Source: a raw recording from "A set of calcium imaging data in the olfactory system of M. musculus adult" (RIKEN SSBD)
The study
In vivo two-photon GCaMP imaging of the adult mouse olfactory system (sensory neuron cell bodies, their axon terminals in glomeruli, mitral/tufted cells), made to compare activity during nasal airflow (natural breathing, artificial sniffing or continuous flow) and during odors at several dilutions.

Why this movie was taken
It is one of a series with guaiacol or acetophenone under periodic or continuous airflow. Here: guaiacol 1:1000 with periodic airflow, one artificial sniff per 0.6 s; target: mitral/tufted cells, dendrites in glomeruli. Odor, dilution, airflow and structure are inferred from labels or signals; GCaMP variant not recorded. Both panels show the same 509 x 24 µm strip, 0.66 µm per pixel. Top: fluorescence, gray, lightly smoothed. Bottom: dF/F against the mean of 47-52 s, 4 µm blur, detector offset not subtracted: black no change, red +30%, yellow +80%, white +150% or more, blue -25%, cyan -50%. 207 frames, 0.106 s apart, each the mean of 3 scans, cover 47.0-68.8 s of a 76 s recording. Stimulus times are not recorded; odor onset at about 54 s is inferred from other trials. No motion or bleaching correction; no breathing trace.

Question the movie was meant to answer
Does fluorescence along the strip change with the sniff cycle or around the odor period, and if so where, when and in which direction?

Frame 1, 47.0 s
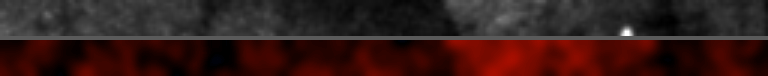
The mitral and tufted cells of this olfactory bulb spread their apical dendrite tufts inside glomeruli, where axons of sensory neurons sharing one receptor type converge. Those axons release glutamate onto the tufts, while periglomerular and short-axon cells shape the response through inhibition. GCaMP brightens as calcium enters the dendrites through glutamate receptors and voltage-gated channels, so it reports activity indirectly and more slowly than spikes. Known work shows that airflow alone can drive some sensory neurons mechanically, and therefore some glomeruli, at the sniff rhythm. Guaiacol, probably arriving near 54 s, will test whether odor adds to, replaces or suppresses that rhythm.

At 47.0 s, before the inferred odor, the tufts are not all equally active. Dendrites in one domain right of the strip's middle sit about 15-20% above their 5 s mean, and its abrupt left edge coincides with a step in resting fluorescence, probably a glomerular border. Dendrites elsewhere are raised by only about 5%. This domain may be caught near the peak of an airflow-locked calcium transient, but spontaneous activity or a slow decline through the baseline window would look the same in one frame. Repetition every 0.6 s, about six frames, would favour airflow.

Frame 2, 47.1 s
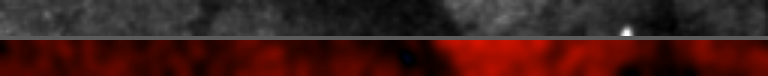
The dendrite tufts are probably still gaining calcium along the whole strip. In the domain right of the middle dF/F rises only from about +16% to +20%, and dendrites elsewhere climb by a similar few percent, at the far right from about +6% to +11%. Each step barely exceeds frame-to-frame noise, but all have the same sign. Within one domain, a shared rise is what common glutamate input from one glomerulus's sensory axons would produce, helped by electrical coupling between sister mitral/tufted cells known from other work. A rise shared between domains points to a drive that reaches many glomeruli at once, as airflow could. The strip was therefore probably caught on the rising side of a transient rather than at its peak, and a steady decline through the baseline becomes less likely.

The strongest domain keeps its left border at the step in resting fluorescence, as a glomerular boundary would. With one interval, neither airflow nor spontaneous firing can be assigned as the cause.

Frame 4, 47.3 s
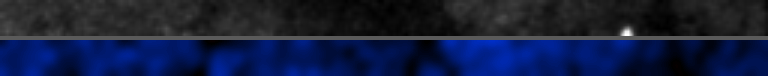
The tufts' calcium signal collapses in about 0.2 s, along almost the whole strip. Dendrites right of the middle fall from about 20% above their mean, through roughly the mean, to about 15% below it, and the more weakly raised neuropil to the left drops to about 10% below its mean too. The domain therefore peaked near 47.1 s, and the decline is shared by several probable glomeruli rather than confined to one.

A common pause in sensory input between sniffs could do this: glutamate release stops, calcium is pumped out, and inhibition may hasten the fall. Values below the mean need not indicate inhibition, because the baseline averages peaks and troughs together.

The fall is fast for GCaMP and nearly synchronous, so axial tissue movement may contribute. Resting borders stay in place, arguing only against a sideways shift. Recurrence every 0.6 s would support airflow locking but not exclude airflow-locked movement.

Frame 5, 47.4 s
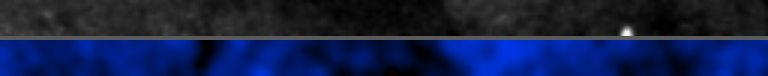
The tufts are still losing calcium, but the fall is slowing, as expected when input has stopped and the remaining calcium is being cleared. Dendrites right of the middle, which dropped by more than 30 percentage points in the previous 0.2 s, sink only a little further, to nearly 20% below their mean. Neuropil to the left deepens slightly and patchily. This domain therefore swings furthest in both directions, which suggests that its glomerulus receives the strongest rhythmic drive.

Dendrites at the far right end show the clearest new drop, from about 6% to 13% below their mean. They may belong to another glomerulus whose activity ends slightly later, though one frame cannot separate a lag from noise. Narrow zones near zero remain between the falling areas. They could be less active tissue between glomeruli, but the uncorrected detector offset also shrinks dF/F where fluorescence is dim. A common trough fits a gap between sniffs, while axial movement remains possible.

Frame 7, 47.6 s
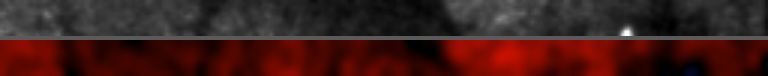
The mitral and tufted dendrites refill with calcium across most of the strip, probably because the next artificial sniff drives their sensory axons to release glutamate again. Tufts right of the middle climb from nearly 20% below their mean, through about zero at 47.5 s, to nearly 20% above it. This nearly repeats their 47.0 s state one 0.6 s cycle later, as airflow locking predicts, though one repeat is thin evidence.

The recovery is staggered. Dendrites at the far left end are already raised at 47.5 s, while neuropil beside them and tissue toward the far right are still slightly below their mean and become only weakly raised. The far right lag suspected earlier gains some support, and could reflect later or weaker input to other glomeruli. A uniform brightness change would not produce this order, but uneven axial movement could. The rise is about as fast as the fall, whereas GCaMP usually decays more slowly than it rises, so movement may still contribute.

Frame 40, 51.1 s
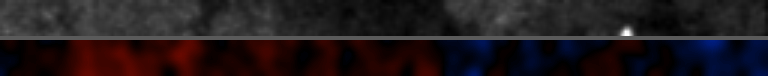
The mitral and tufted dendrites keep the same calcium rhythm through several more sniffs, so little adaptation is evident before the inferred odor. Tufts right of the middle still swing most, from about 17% above their mean at 50.7 s to nearly 20% below it at 51.0 s, and they refill toward the mean by 51.1 s. The cycle still lasts 0.6 s, which makes chance spontaneous firing unlikely and airflow locking more likely. The slightly lower peak may reflect when frames sample each cycle.

Dendrites in the left half lead: they are just below their mean at 50.8 s while those at the far right remain raised, and recover first at 51.1 s. Averaged over these cycles the far right trails the left half by about 0.05 s, and lagging in both directions favors delayed input over merely weak input. Glomeruli probably differ in sniff phase, as other work shows. Under continuous airflow the same dendrites show no such rhythm, which ties it to the airflow pulses, though airflow-locked tissue movement remains possible.

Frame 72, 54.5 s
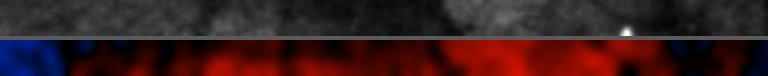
Dendrites across much of the strip begin to rise ahead of their sniff rhythm, which may be the first sign of guaiacol reaching their sensory axons. The preceding cycle runs much as before: tufts right of the middle bottom out about 20% below their mean at 54.0 s, the left part recovers first at 54.1 s, and calcium is raised at 54.2-54.3 s. It then falls at 54.4 s, but instead of continuing toward the trough due near 54.6 s, the tufts right of the middle jump from just below their mean to nearly 20% above it at 54.5 s, joined more weakly by left-centre dendrites at about +10%.

The timing is unusual rather than the size, since airflow alone gave similar peaks. Odor-evoked glutamate arriving about a tenth of a second before the mechanical drive could explain it. Far-left dendrites instead drop to about -10%, on the way to their ordinary trough, so inhibition need not be invoked. One frame cannot exclude axial movement or a mistimed sniff; sustained elevation would favor odor.

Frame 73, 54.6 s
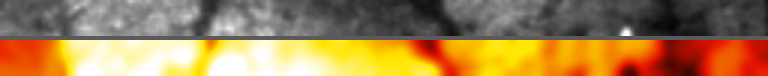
The mitral and tufted dendrites now flood with calcium along nearly the whole strip, most likely because guaiacol has reached the epithelium and many sensory axons release large amounts of glutamate together. Left-half tufts jump in one 0.1 s frame from about +5-10% to roughly +100-135%, several times any airflow peak, when the airflow rhythm predicted a trough. The modest rise at 54.5 s was therefore probably the response's leading edge; when guaiacol comes under continuous airflow, the same right-of-middle tufts also rise first.

The ranking of domains reverses: tufts right of the middle, the strongest followers of airflow, reach only about +55-70%, so odor sensitivity and airflow drive seem to differ between glomeruli. Far-left dendrites swing from -10% to about +45%, so their dip was not lasting inhibition. Narrow, weakly responding seams now separate the domains, probably tissue between glomeruli.

Axial movement is an unlikely main cause, because fluorescence more than doubles while borders and the small bright body stay put.

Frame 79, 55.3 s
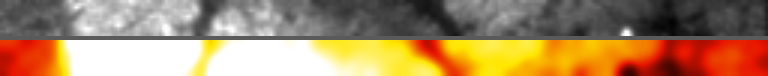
Guaiacol now drives the mitral and tufted dendrites in sniff-locked volleys. Much of the left half exceeds +150%, where the scale clips, at 54.7-54.8 s, falls to about +120% by 55.1 s, then surges again at 55.3 s, roughly 0.6 s after the first jump. Each sniff probably delivers fresh odor, and calcium does not clear fully between sniffs.

Far-left dendrites peak near 54.8 s, also beyond +150%, so their 54.6 s value was only the foot of a later response. They sink to about +40% and have not restarted as their neighbours refill, although they kept pace under airflow alone; their sensory axons may be recruited later in the sniff by odor. Far-right dendrites cycle too, from about +80% to +20%, and are only beginning to restart.

Tufts right of the middle, the strongest airflow followers, instead hold near +75-85% with little ripple. Sustained or overlapping input could mask their rhythm, as could slow calcium clearance or a saturating response.

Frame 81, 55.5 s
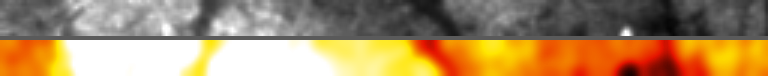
The second odor volley is now reaching the late glomeruli. Far-right dendrites climb from about +30% to +60% within one 0.1 s frame and then level off, while far-left dendrites rise more gently, from about +40% to +60%. Both follow the left-half tufts, which had already surged at 55.3 s. This repeat of the order supports a later arrival of guaiacol-driven input at the two ends, perhaps because their sensory axons come from less accessible epithelium or bind guaiacol more weakly. Most left-half tufts stay above the +150% clip, so their peak cannot be timed.

Tufts right of the middle lose calcium meanwhile, from about +80% to +65%, and the neuropil beyond them sinks too, to about +45%. Their excitation may simply end earlier in the sniff, or inhibition recruited by the strongly driven neighbours may curb it; calcium alone cannot separate these. Opposite changes side by side argue against a uniform focus shift.

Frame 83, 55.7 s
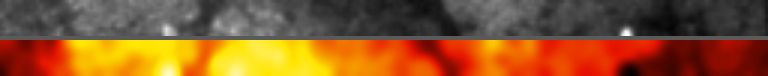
The second guaiacol volley is ending, and the mitral and tufted dendrites are losing calcium along nearly the whole strip, as expected in the gap between sniffs when glutamate release wanes. The strongest left-half tufts drop from beyond the +150% clip to about +75-90%. That is below their previous trough of about +120%, so calcium is not building up from sniff to sniff. Sensory adaptation, growing inhibition or less odor could each explain this.

Far-right dendrites fall from about +60% through +40% to +15%, and far-left ones from about +60% to +20%. They began late but do not finish late, so delayed arrival alone does not describe them: their input is also brief, or inhibition cuts it short.

Tufts right of the middle fall more gently but steadily, from about +65% through +60% to +45%. Their slower decline fits prolonged input or slower clearance, and such unequal falls argue against focus drift as the main cause.

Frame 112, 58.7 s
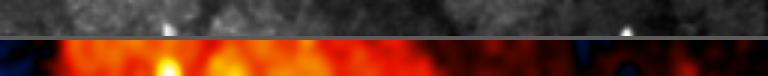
The mitral and tufted dendrites still respond to guaiacol sniff by sniff about 4 s after onset, but the sustained part of their response has shrunk. The strongest left-half tufts still pass the +150% clip at 58.3-58.4 s, then empty to about +50% by 58.7 s, below their +75-90% of 55.7 s.

Tufts right of the middle lose much more: they peak near +40% instead of about +80%, and now fall almost to their mean, so their rhythm is plain again. Prolonged input probably masked it earlier. Far-left peaks have dwindled from beyond +150% to about +40%, whereas far-right peaks settle near +55%.

Such unequal losses argue against bleaching or a general drop in odor supply as the sole cause. Sensory adaptation, presynaptic inhibition of the axons and local inhibition of the dendrites could each act differently between glomeruli. The order persists: tufts right of the middle crest first and both ends peak after the left half has surged, so response size has changed more than timing.

A small left-half body, of cell-body size, stays well above +100% between volleys while the tufts around it empty, so it clears calcium more slowly.

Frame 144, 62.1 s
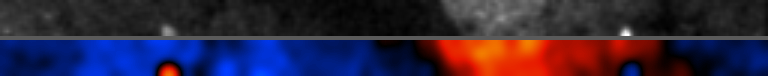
The guaiacol-driven excitation has ended, and the dendrites pass through a pause before airflow drives some of them again. Left-half tufts fell from an odor trough of about +50% to their mean by about 61 s and then to 10-20% below it. Most stay there through a whole sniff cycle with little ripple, so their airflow response is nearly lost too; only the far-left end keeps a small rhythm. Odor delivery has probably stopped near 60.5 s, leaving their sensory neurons adapted. Other work links airflow and odor responses to the same transduction cascade, so adaptation could blunt both; lingering inhibition is the alternative.

Tufts right of the middle first sank deepest, to about 30% below their mean at 61.1-61.2 s, and skipped the airflow peak due near 60.8 s, as inhibition or silenced input after odor might cause. They then resume and grow, from about +30% at 61.4 s to +60% at 62.0 s, against roughly ±20% before odor, with a trough of about -15% between. Release from lateral inhibition or a rebound might enlarge the peak. Such opposite changes argue against bleaching or focus drift alone.

The left bright body, probably a cell body, is still near +50% at its centre while declining, consistent with slower calcium clearance than in the tufts.

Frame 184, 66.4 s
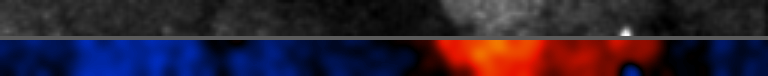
The mitral and tufted dendrites of the left half are regaining their airflow rhythm, as expected if their sensory axons are recovering from adaptation. Their calcium now swings each sniff from about 20% below the mean to 3-7% below it, whereas near 62 s it stayed low with little ripple. Recovery is partial, and fading inhibition or slow bleaching may contribute to the shift.

Tufts right of the middle remain enhanced: they jump from about their mean at 66.0 s to +60% at 66.2-66.3 s. Their trough, about -15% before the 62.0 s peak, now reaches roughly the mean or just below it, while the peak is no higher than at 62.0 s. Compared with ±20% before odor, the peak has grown far more than the trough has risen, which suggests higher gain on top of a small upward shift. Persistence over more than 4 s makes a brief rebound less likely; reduced lateral inhibition, a slow rise in excitability or residual odor remain possible.

The left bright body has faded into its surroundings, so its lingering brightness was a slow after-response, consistent with a cell body clearing calcium, though a small focus shift could also hide it.

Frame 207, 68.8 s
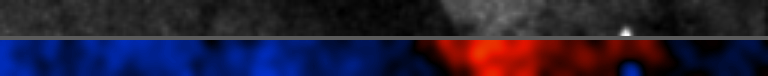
The mitral and tufted dendrites end the movie in a clear airflow rhythm, but with a different balance between glomeruli than before odor. Left-half tufts now swing from nearly 20% below their mean at 68.4 s to almost the mean at 68.6-68.7 s, slightly more than near 66 s, which fits sensory axons recovering from adaptation. Far-right dendrites still crest a little after them, but over the last sniffs the delay averages only about 0.01-0.02 s, against about 0.05 s before odor, so the pre-odor order has not fully returned.

Tufts right of the middle climb from about 5% below their mean at 68.4 s to about +60% at 68.6 s, against roughly ±20% before odor. Their peak-to-trough swing is therefore about 1.7 times its pre-odor size, suggesting higher gain, perhaps through reduced inhibition or facilitated input.

The small bright body on the right still sits about 10% below its mean amid raised dendrites, as it has since shortly after the odor, so bleaching or a slow tissue shift may contribute to the lasting offsets.

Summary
Mitral and tufted dendrites take up calcium when sensory axons release sniff-timed glutamate inside glomeruli, while local inhibition shapes the result. From 47.0 to about 54.4 s, airflow alone probably drove a 0.6 s rhythm, strongest (about ±20%) in tufts right of the middle; left-half dendrites led slightly and far-right ones trailed them by about 0.05 s. From 54.5 s, guaiacol probably added a much larger drive. The strongest left-half tufts passed +150% and the ranking reversed, in about ten separate volleys. The response weakened unequally: by 58.7 s, far-left and right-of-middle tufts had lost most, while left-half peaks stayed high. Excitation ended abruptly near 60.5 s, so odor probably lasted about 6 s. A pause followed, in which right-of-middle tufts sank to -30% and skipped a sniff. Left-half dendrites sank 10-20% below their mean and nearly lost their rhythm, partly regaining it by 68.8 s. Tufts right of the middle instead resumed with enlarged sniff peaks of about +60%.

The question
Fluorescence clearly changes with both. Airflow cycles recur every 0.6 s (47.0, 47.6 s), strongest right of the middle, with small regional lags. The inferred odor period raises nearly the whole strip (54.6 s), most in the left half, with volleys at the same interval until about 60.5 s. Afterward all domains dip, then diverge: the left half lies below its mean, while tufts right of the middle swing higher (62.0, 68.8 s). The movie answers where, when and in which direction clearly, but cause only partly. In trials with continuous airflow the pre-odor and post-odor rhythms are absent, so they depend on the airflow pulses. Airflow-locked movement alone fits poorly, because the left half nearly loses its rhythm while its neighbour's grows. Without stimulus or breathing records, odor timing is inferred, and bleaching or drift may add to the late offsets. A second guaiacol trial repeats the main pattern.

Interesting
1. Tufts right of the middle respond to airflow more strongly after odor, for more than 7 s: peaks rise from about +20% to +60%, and the peak-to-trough swing grows about 1.7-fold. The same happens after guaiacol in a second trial and after acetophenone, but no such sniff peaks appear under continuous airflow, so drift is an unlikely sole cause and the effect is not specific to guaiacol. Reduced lateral inhibition or facilitated input could raise their gain; the mechanism is uncertain. Blank-odor trials would show whether odor is needed; imaging the axon terminals and blocking inhibition would locate the cause.

2. The strongest airflow followers are not the strongest guaiacol responders, and left-half tufts lose most of their airflow rhythm after odor. Glomeruli may differ in mechanical and odor sensitivity, with shared adaptation afterward. Under continuous airflow the right-of-middle tufts respond more strongly to guaiacol (about +115%) and fade less, so pulsed airflow may limit their odor response. After acetophenone, part of the left half ends above its mean instead of below, which argues against bleaching as the main reason for its late offset. I am fairly confident of the ranking, less of adaptation. Varying flow and dilution separately, while imaging axons, would test both.

3. A left bright body, of cell-body size, brightens with the first volley, stays well above +100% between volleys as the surrounding tufts empty to +50%, and returns to its mean only near 65 s. It may be a cell body accumulating and slowly clearing calcium. Its identity is uncertain; volumetric imaging and a cell-type marker could establish it and exclude focus shift.

